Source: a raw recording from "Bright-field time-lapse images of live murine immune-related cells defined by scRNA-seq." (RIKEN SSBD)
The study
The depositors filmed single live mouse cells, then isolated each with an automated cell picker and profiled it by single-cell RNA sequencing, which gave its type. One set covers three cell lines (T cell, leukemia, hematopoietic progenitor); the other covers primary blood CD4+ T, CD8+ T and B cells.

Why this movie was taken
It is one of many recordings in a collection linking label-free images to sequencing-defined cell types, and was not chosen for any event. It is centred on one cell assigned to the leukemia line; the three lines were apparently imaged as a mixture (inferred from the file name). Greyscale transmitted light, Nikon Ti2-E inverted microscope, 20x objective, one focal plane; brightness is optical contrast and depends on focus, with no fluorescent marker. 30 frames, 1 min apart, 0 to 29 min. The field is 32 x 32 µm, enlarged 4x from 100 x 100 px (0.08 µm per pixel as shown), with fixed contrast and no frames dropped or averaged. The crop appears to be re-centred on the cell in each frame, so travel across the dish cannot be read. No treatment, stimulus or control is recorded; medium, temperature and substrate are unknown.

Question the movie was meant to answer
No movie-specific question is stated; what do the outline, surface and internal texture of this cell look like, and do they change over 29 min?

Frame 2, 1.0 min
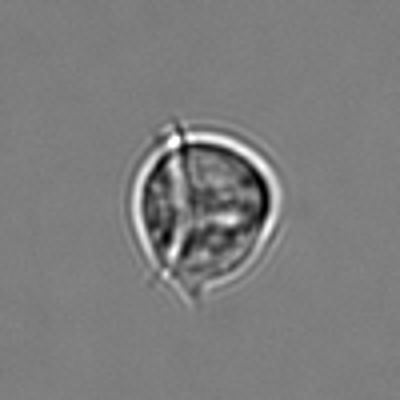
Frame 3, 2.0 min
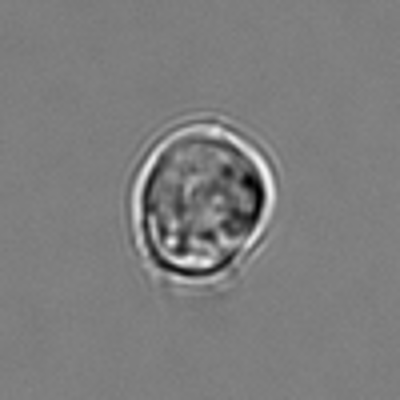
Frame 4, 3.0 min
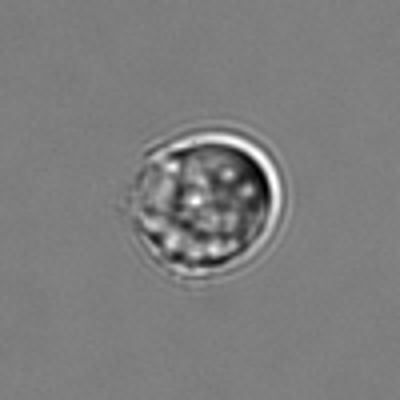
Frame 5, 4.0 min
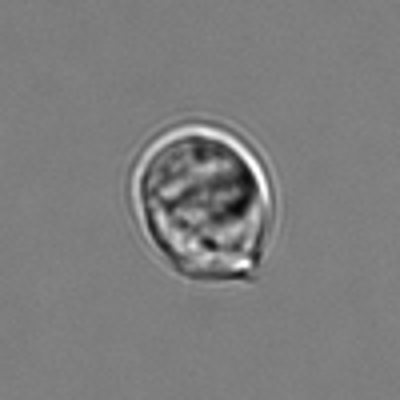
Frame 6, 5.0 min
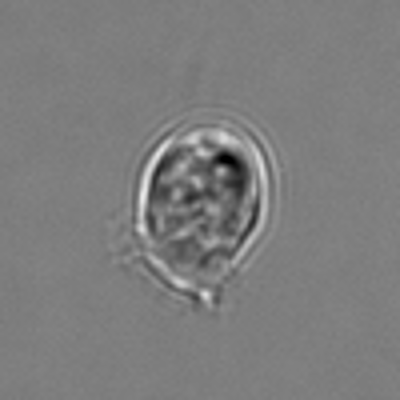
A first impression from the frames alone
Corners, crossing band, flat base and crescents could be views of one flat or concave face. The cell shows a band ending at two bright margin spots at 1 min, a flat base with a sharp corner at 4 min, a flattened edge between corners at 26 min, and two bright margin spots at 27 min whose intervening side becomes a double-edged crescent at 28 min. A single flattened or dished face with a raised rim could give all of these: a chord or flat edge from the side, a crescent when oblique. Processes often lie at its corners, as at 14 and 16 min. A contractile or formerly adherent face could have this geometry. This joins features the notes explain separately, but chord lengths differ and nearly opposite processes at 18 min do not fit one small face.

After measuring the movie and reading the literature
Surface folds, probably not one flat face
Corners, stripes, flat edges and crescents are visible on one rounded mouse leukemia cell, but they fit poorly with one fixed flat or dished patch and look more like several short-lived folds of the cell surface, although the images cannot settle it.

First, what fails or cannot be tested. No label, focal series or faster sampling exists, so membrane sheets, actin and fold lifetime are untested. A blind search for straight interior lines found them in 5 of 30 frames here, 0 and 1 of 30 in two sister leukemia movies, and 3 and 2 of 30 in two progenitor movies. Bands are therefore not a leukemia trait. The 27 min spots are not joined by a line, and the hand-drawn lines at 4 and 17 min failed their test; the blind search did recover the 1 and 17 min bands, but the 19 min band only at p=0.07.

What is seen in this one cell is nevertheless varied: 8 of 11 hand-marked features exceed random lines, with flat edges of 5.0-6.4 um, bands of 10.3-10.7 um and crescents of 7.7-9.8 um. At 1 min the cell margin lies 2.6 um beyond a nearly straight band, so cell body lies on both sides. An edge-on flat or dished face would have nothing beyond it, and a tilted one an arc bowed about 3 um. Processes sit at two sites at 12 and 18 min.

One circular face on a sphere gave chi2 98 for 24 data, against 6-20 in 12 simulated single-face cells. This depends on landmark error: it falls to 43 at 0.6 um, 24 at 0.8 and 16 at 1.0 um, and omitting four frames leaves a degenerate good fit. Without treating the bands as the rim, the fit tests nothing. The single face is thus unsupported and disfavoured, about 12%, not excluded.

The proposed change between 27 and 28 min cannot be followed: texture one minute apart correlates at 0.25, distant frames 0.21, a rotated copy at least 0.99. Rolling and reshaping remain inseparable.

Could the processing make this? The enlargement, halo and focus can thicken or double edges, and re-centring hides travel; no frames were averaged. Double margins and facets also occur in a progenitor cell, so crescent edges may be partly optical. Protruding spikes are harder to explain so.

Most likely, at about 70%, several transient folds are seen from different angles, some perhaps cups. By eye, similar forms occur in 2 of 5 other movies, with one not testable. The nearest paper opened shows HL-60 cells making free-standing sheets and rosettes lasting about 60 s; ruffles, veils and circular folds are also described. The record describes none of this and no linked paper was found. Nothing mechanistic is left as new: an ordinary, unlabelled example. Fast 3D membrane imaging would decide whether one region keeps producing the folds.

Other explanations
1. One persistent circular flat or dished face, about 12%. Test run: common face on one sphere. At 0.4 um error chi2 98 for 24 data (12 parameters) against 6-20 in 12 of 12 simulated single-face cells, diameter recovered within about 0.3 um. Against this rejection: it weakens to 43 at 0.6 um error, 24 at 0.8 and 16 at 1.0 um, where one face is tolerable; dropping frames 2, 20, 24 and 29 gives chi2 3, but at the edge of the grid (2a 13.4 um, R 7.0), a degenerate answer; treating the 23 and 28 min crescents as edge-on faces gives 56. Even with face size and cell radius free, frames 2, 20, 29 (and weakly 24) fit badly at 0.4 um (14.0, 18.1, 12.1, 6.3). Without the inner line the fit tests nothing. So disfavoured for a rigid face on a sphere, not excluded for a deforming one. Unequal chords alone do not refute it.
2. A cup or dish in some frames only (6, 16 min): about 30%, compatible with folds.
3. Uropod, contractile or formerly adherent pole as common cause: under 10%; untested, no myosin or adhesion data.
4. Optical effects (halo, focus, ringing, interpolation): about 10% for the whole set, higher (about 40%) for the double edges of the crescents and chance texture for weak bands (19 min).

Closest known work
Nearest: PMC5614560 (opened, passages): HL-60 cells by lattice light-sheet. Same: free-standing flat sheets projecting into medium, rosettes with T and Y junctions, life about 60 s; similar planar protrusions in Jurkat T cells. Differs: human, fluorescent, 3D, crawling cells.
PMC11507850 (opened, passages): ruffle review; linear and circular ruffles, tent-pole veils between two extensions. Differs: mostly adherent cells.
PMC8355319 (opened, passages): macrophage ruffles and cups; tent poles in RAW 264.7, not BMDM. Differs: labelled adherent cells.
PMC8042924 (not opened; search opening only): Rac1-driven untemplated lamellar ruffles.
Left as new: nothing mechanistic; only an unlabelled bright-field example in one mouse leukemia-line cell.

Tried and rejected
Outline curvature: halo made the contour wavy; flat runs no longer than 3.4 um and visible edges missed, so its negatives are not counted. First ridge tracer jumped to the margin at 1 and 27 min; replaced by a pinned trace. Detector of signal outside the halo missed visible processes; unused. Chord inequality as a refutation: rejected, tilt shortens chords. My earlier wording that progenitors lack crescents: withdrawn. Line brightness as a marker of leukemia cells: failed.

